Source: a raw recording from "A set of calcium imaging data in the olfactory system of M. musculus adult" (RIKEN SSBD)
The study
In vivo two-photon GCaMP imaging of the adult mouse olfactory system, comparing activity during nasal airflow (natural breathing, artificial sniffing or continuous flow) and during odors at several dilutions.

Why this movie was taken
It is one recording of a series, not chosen for what it shows. It images olfactory bulb mitral/tufted cells (dendrites in glomeruli, inferred; GCaMP variant not recorded). File labels suggest valeraldehyde at 1:10000 and periodic airflow, one artificial sniff per 0.6 s. Stimulus times are not recorded; onset of the first of six presentations at about 48 s is inferred from other trials and unconfirmed here. Both panels show the same 509 x 24 µm strip, 0.66 µm per displayed pixel (enlarged 3x). Top: gray fluorescence, lightly smoothed. Bottom: dF/F against the mean of 41-46 s, blurred by 4 µm, offset not subtracted: black no change, red +30%, yellow +80%, white +150% or more, blue -25%, cyan -50%. The 188 frames, 0.106 s apart (each the mean of 3 scans), cover 41.0-60.8 s of a 315 s recording. Motion and bleaching are uncorrected, so movement or focus shifts can alter dF/F.

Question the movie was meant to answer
Does fluorescence along the strip change with the sniff cycle or around the inferred odor time, and if so where, when and in which direction?

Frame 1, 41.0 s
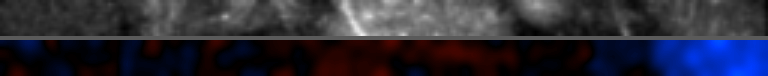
The strip crosses the input layer of the mouse olfactory bulb, where sensory axons carrying one odorant receptor type converge on a glomerulus and release glutamate onto the apical dendritic tufts of its mitral and tufted cells. Spiking and synaptic input let calcium into these dendrites, and GCaMP brightens. Periglomerular and short-axon cells restrain this input, so calcium can also fall below its resting level. In other work, many olfactory sensory neurons also respond to airflow pressure, so sniffing alone can drive some glomeruli rhythmically (PMC13116878). This recording asks whether calcium here follows the 0.6 s artificial sniff, and whether dilute valeraldehyde, expected near 48 s, adds to or disrupts that rhythm.

No odor is expected yet. A broad bright patch of neuropil, roughly 100 µm across, is probably one glomerulus; a thin bright process at its edge is probably a dendrite, and the rounded body beyond it could be a soma or a small tuft. The patch sits close to its baseline, slightly above. The dim neuropil at the strip's far end, beyond that body, is about a fifth below its own 41–46 s mean across some 75 µm, a glomerulus-sized domain. Its calcium therefore probably varies before odor, perhaps caught in a sniff trough, although a focus shift is not excluded.

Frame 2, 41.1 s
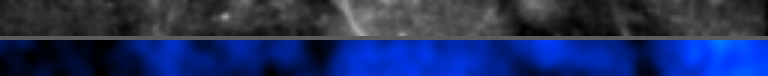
Fluorescence drops together in almost every domain within about 0.1 s. The putative glomerulus goes from slightly above its mean to roughly 20% below, the rounded body beyond it dims and loses definition, and the already low far end sinks further. Only the neuropil at the opposite end stays patchily near baseline.

Two explanations fit. Mitral/tufted dendrites in several glomeruli could be clearing calcium together after a shared, airflow-driven input; a fall of about a fifth in 0.1 s is quick but within reach of a fast GCaMP. The brain could instead be moving axially with breathing or pulse, which would also touch the body and the neuropil alike. The thin process keeps its lateral position while fading, so sideways movement is unlikely, but a focus shift is not excluded, and nothing here yet favours it. A sniff-locked rhythm would have to recur every 0.6 s, and one drop cannot show that. No odor is expected yet.

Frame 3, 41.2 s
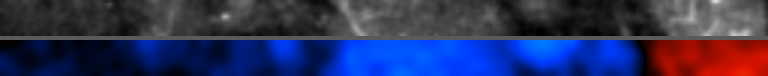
The mitral/tufted dendrites at the strip's far end abruptly fill with calcium, probably because their sensory axons have just fired together on a puff of airflow, since no odor is expected yet. Within about 0.1 s, this domain climbs from about a quarter below its mean to roughly 20% above, and fine branching processes emerge within it. The rise stops at a sharp border beside the dim gap, as expected if the domain is a single glomerulus whose receptor-matched axons drive its tufts together.

Meanwhile, the large central glomerulus and the rounded body keep dimming, to roughly a quarter below their means. Their calcium is probably still decaying, with inhibition possibly contributing. Such opposite changes are hard to explain by one shared focus shift, so the far end's low signal was more likely a calcium trough. Sniff-locking still needs a repeat near 41.8 s.

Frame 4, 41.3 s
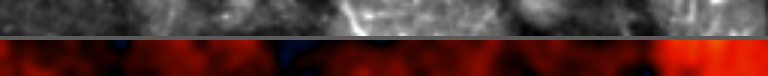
The rest of the strip now joins the rise that the far-end glomerulus began. The central glomerulus rebounds in about 0.1 s from roughly 30% below its mean to about 10% above it, the thin process at its edge and the rounded body brighten again, and the neuropil at the opposite end also rises slightly. The far-end domain climbs further, to about a third above its mean.

The likeliest reading is that a shared airflow puff excites several glomeruli, and the far-end mitral/tufted dendrites respond about one frame earlier. In other work, glomeruli differ in sniff latency and strength, through receptor sensitivity, airflow access and local inhibition, and tufted and mitral cells prefer different sniff phases (PMC7378796). A rebound this fast, across the body and neuropil alike, leaves room for some brain tissue re-entering focus, but that alone would not make the far end rise while the centre fell. A repeat near 41.8 s would show periodicity, although breathing-locked motion could repeat too.

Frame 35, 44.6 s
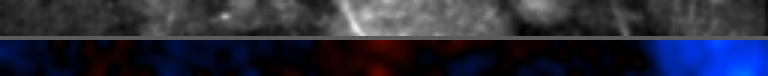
The mitral/tufted dendrites are still cycling through calcium rises and falls before any expected odor, with no clear change in baseline or lasting change in amplitude, and the glomeruli keep different phases. Each cycle since 41.3 s lasts 0.60 s, the artificial sniff interval. The far-end domain is about 35–40% above its mean at 44.3 s while the central glomerulus is slightly below its own. The central glomerulus and rounded body then rise within one frame to about 25% above as the far end falls steadily, reaching about 20–25% below its mean by 44.6 s.

The far end leads the centre by about 0.13 s, as it did near 41.2 s, and the pattern closely resembles 41.0 s, six sniffs earlier. That fits airflow-driven axonal input at glomerulus-specific latencies. In other work most glomeruli lock to the sniff without added odor (PMC7378796). The neuropil at the opposite end barely takes part, swinging by only a few percent.

The far end's fine branches dim in place behind the same sharp border, which suits calcium better than tissue movement. Focus shifts may still add to the fast rise shared by the central glomerulus and rounded body.

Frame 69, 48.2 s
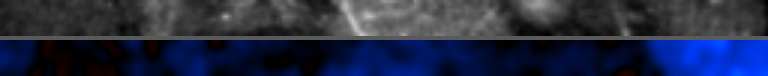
The glomeruli keep cycling in sequence as the inferred odor time arrives, with no sustained calcium rise that would mark a valeraldehyde response. The far-end mitral/tufted dendrites peak first, about a third above their mean at 47.9 s while the central glomerulus is still slightly below its own. The central glomerulus and rounded body then jump to roughly 20–25% above within one frame as the far end falls. By 48.2 s the far end is again about 20% below its mean, much as at 44.6 s. The far end still leads by about 0.13 s, which again fits sniff-locked axonal input with glomerulus-specific latencies.

The neuropil at the opposite end is also up by about 10% at 47.9 s, more than its usual few percent, so the early phase is not unique to the far end. The central peak matches the one near 44.4 s, so the airflow response has neither grown nor shrunk. Odor would probably need another sniff or two to show, so its effect remains untested.

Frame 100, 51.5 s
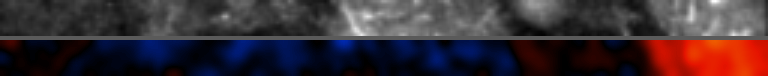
Calcium surges in some mitral/tufted domains and is suppressed in others for two sniffs, as expected if an odor reaches receptors feeding only some of these glomeruli. At 49.05 s a domain between the opposite end and the centre, about 100 µm long and so one or two glomeruli, jumps from just below its mean to about 50% above, and to more than 80% in its brightest processes; its airflow peaks had reached only 12–14%. The rounded body and its neighbouring tissue, about 80 µm that behave as one domain, follow to about 40% above, and the opposite end reaches 35% on the first sniff. All fall and, except the opposite end, rise almost as high again at 49.7–49.8 s.

Between these domains the central glomerulus loses its positive peaks, reaching only its mean at 49.3 and 49.9 s and dipping to 35% below; the far end's peaks are roughly halved, to 15–20%. Neighbours change in opposite directions across sharp borders while their branches stay in place, so one focus shift cannot explain this. Excited glomeruli may recruit periglomerular or short-axon inhibition of their neighbours; in other mice, stronger excitation of some glomeruli accompanies stronger suppression of others (PMC11908152). Weaker axonal drive could also explain the loss.

The 0.6 s rhythm keeps its phase. By 50.4–50.9 s the centre and far end are restored, while the first excited domain stays about 10% below its sniff-cycle norm, barely reaching baseline at its peaks through 51.5 s. Onset about 1 s after the inferred time suits valeraldehyde, but one unmarked trial cannot identify the stimulus.

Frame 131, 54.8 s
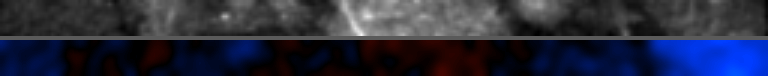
The first excited domain gradually recovers from its after-suppression while the airflow rhythm runs on everywhere else. Its sniff peaks, only about 2% above its mean at 51.6–52.2 s, climb to 6–8% by 52.8–53.4 s and stay near 5–7% at 54.6 s, still short of the 12–14% before 49 s. The rounded body's peaks are also lower than before, near 10–15%. Lingering inhibition, receptor-neuron adaptation or calcium-dependent afterhyperpolarization could each leave the excited dendrites harder to drive for a few seconds. No new sustained response appears.

The central glomerulus and far end keep their usual order. The far end is about 30% above its mean at 54.4 s while the centre is slightly below its own; the centre then jumps to about 25% above, holds for a frame, and returns to baseline by 54.8 s as the far end falls to about 20–25% below. The far end's lead is still about 0.13 s, so the airflow latencies have survived the disturbance.

The opposite end alone brightens by about 20% for one sniff at 54.0–54.1 s, up to a sharp border. Its axons therefore respond irregularly rather than on every sniff, and may have caught leftover odor or fired spontaneously.

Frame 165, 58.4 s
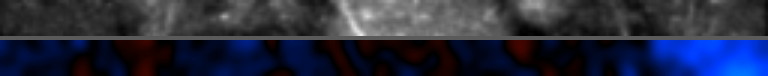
The mitral/tufted dendrites have returned to their airflow rhythm about 10 s after the inferred odor onset, and no second odor-like surge appears. The domain that was excited near 49 s again swings about as widely as before, peaking 10–14% above its mean, so its after-suppression has largely lifted. The far-end tufts are about 30% above their mean at 58.0 s, then fall in even steps to nearly 25% below by 58.4 s, six sniffs after the matching trough at 54.8 s. This gradual, repeatable fall suits calcium clearance and indicator unbinding after a brief axonal volley.

The central glomerulus follows its own course: it rises from about 10% below its mean to nearly 20% above in one frame, holds there for another, then returns to baseline in one more. The thin process, rounded body and intervening dim tissue share much of this step, so some focus movement may contribute, but the lag behind the far end stays at 0.13 s in every stretch of the movie so far outside the odor-like response. Glomerulus-specific latencies therefore remain the simplest account. The central and far-end swings are only slightly smaller than at the start.

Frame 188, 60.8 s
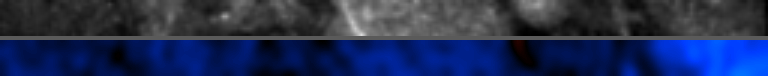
The mitral/tufted dendrites end the movie still cycling with the airflow, nearly 13 s after the inferred odor onset, with no renewed surge or suppression since the brief response at 49–50 s. The far-end tufts are about 25% above their mean at 60.5 s and decline to about 25% below by 60.8 s, matching the trough four sniffs earlier. Repeated axonal volleys followed by calcium clearance remain the likeliest cause.

The central glomerulus is about 5% above its mean at 60.5 s, peaks near 20% one frame later as the far end falls, then drops about 12% below by 60.8 s. Here the rise takes two frames, as expected when a smooth calcium rise is sampled at a different point in the sniff. The rounded body stays near baseline as the glomerulus falls, so they are not perfectly coupled, though motion may still contribute. The steady rhythm shows that the earlier response left no lasting mark: calcium again rises and falls with each sniff in the domains that had been excited and in those that had been suppressed.

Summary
Olfactory sensory axons sharing one receptor converge on a glomerulus, where glutamate drives calcium entry into mitral/tufted dendrites while local interneurons limit it. Here, calcium cycled every 0.60 s before any expected odor, most likely because airflow drove the axons on each sniff. The far-end domain, probably one glomerulus, rose first, swinging from about 25% below to about 30% above its mean. The large central glomerulus followed about 0.13 s later with similar swings, the rounded body and the domains between the opposite end and the centre swung less, and the opposite end barely moved.

At 49.05 s the pattern broke for two sniffs. A domain of about 100 µm between the opposite end and the centre rose to about 50% above its mean, the domain holding the rounded body to about 40%, and the opposite end to about 35% on the first sniff only. The central glomerulus between them lost its positive peaks and dipped to 35% below, and the far end's peaks were roughly halved. The centre and far end recovered by about 50.4–50.9 s. The first excited domain then responded less to airflow, and this after-suppression faded over some 3–5 s. The rhythm kept its phase throughout.

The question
Yes to both parts, with one reservation about cause. Fluorescence follows the sniff cycle along most of the strip, with a constant 0.13 s lead of the far end over the centre outside the response. Around the inferred odor time, beginning about 1 s after 48 s, three domains brightened strongly while the central and far-end domains dimmed relative to their usual cycle. These changes were opposite in neighbouring domains, stopped at sharp borders and left fine structure in place, so a shared movement or focus shift cannot explain them. An odor reaching a subset of receptors fits best. That it was valeraldehyde is likely but unproven: stimulus timing is not recorded and no blank trial is available.

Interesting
1. The central glomerulus lost its airflow peaks while domains on both sides surged. Excited glomeruli may recruit short-axon or periglomerular inhibition; in other mice, suppression of some glomeruli scales with excitation of others (PMC11908152). Reduced drive from its own axons is the alternative. The loss is clear; its cause is uncertain. Repeated odor and blank trials with airflow recorded, imaging the axons, and then local GABA receptor block would separate these.

2. The response lasted only about two sniffs and left the first excited domain less responsive for several seconds. The odor pulse may have been brief, or the axons or dendrites may have adapted. I am confident of the time course, not its cause. Recording odor concentration at the nose and varying pulse length would tell.

3. The far end's 0.13 s lead was the same before and after the response. Its axons may be more pressure-sensitive or less inhibited, or its signal may come from a different mix of tufted and mitral dendrites, which prefer different sniff phases (PMC7378796). Faster imaging, with a calcium-insensitive second fluorophore to rule out motion, would test it.

4. The opposite end followed airflow by only a few percent, yet rose by about 35% on the first odor-like sniff and by about 20% in a single sniff at 54.0 s. Its axons may be insensitive to pressure but responsive to odor. One event of each kind is thin evidence; blank trials and several flow rates would test it.

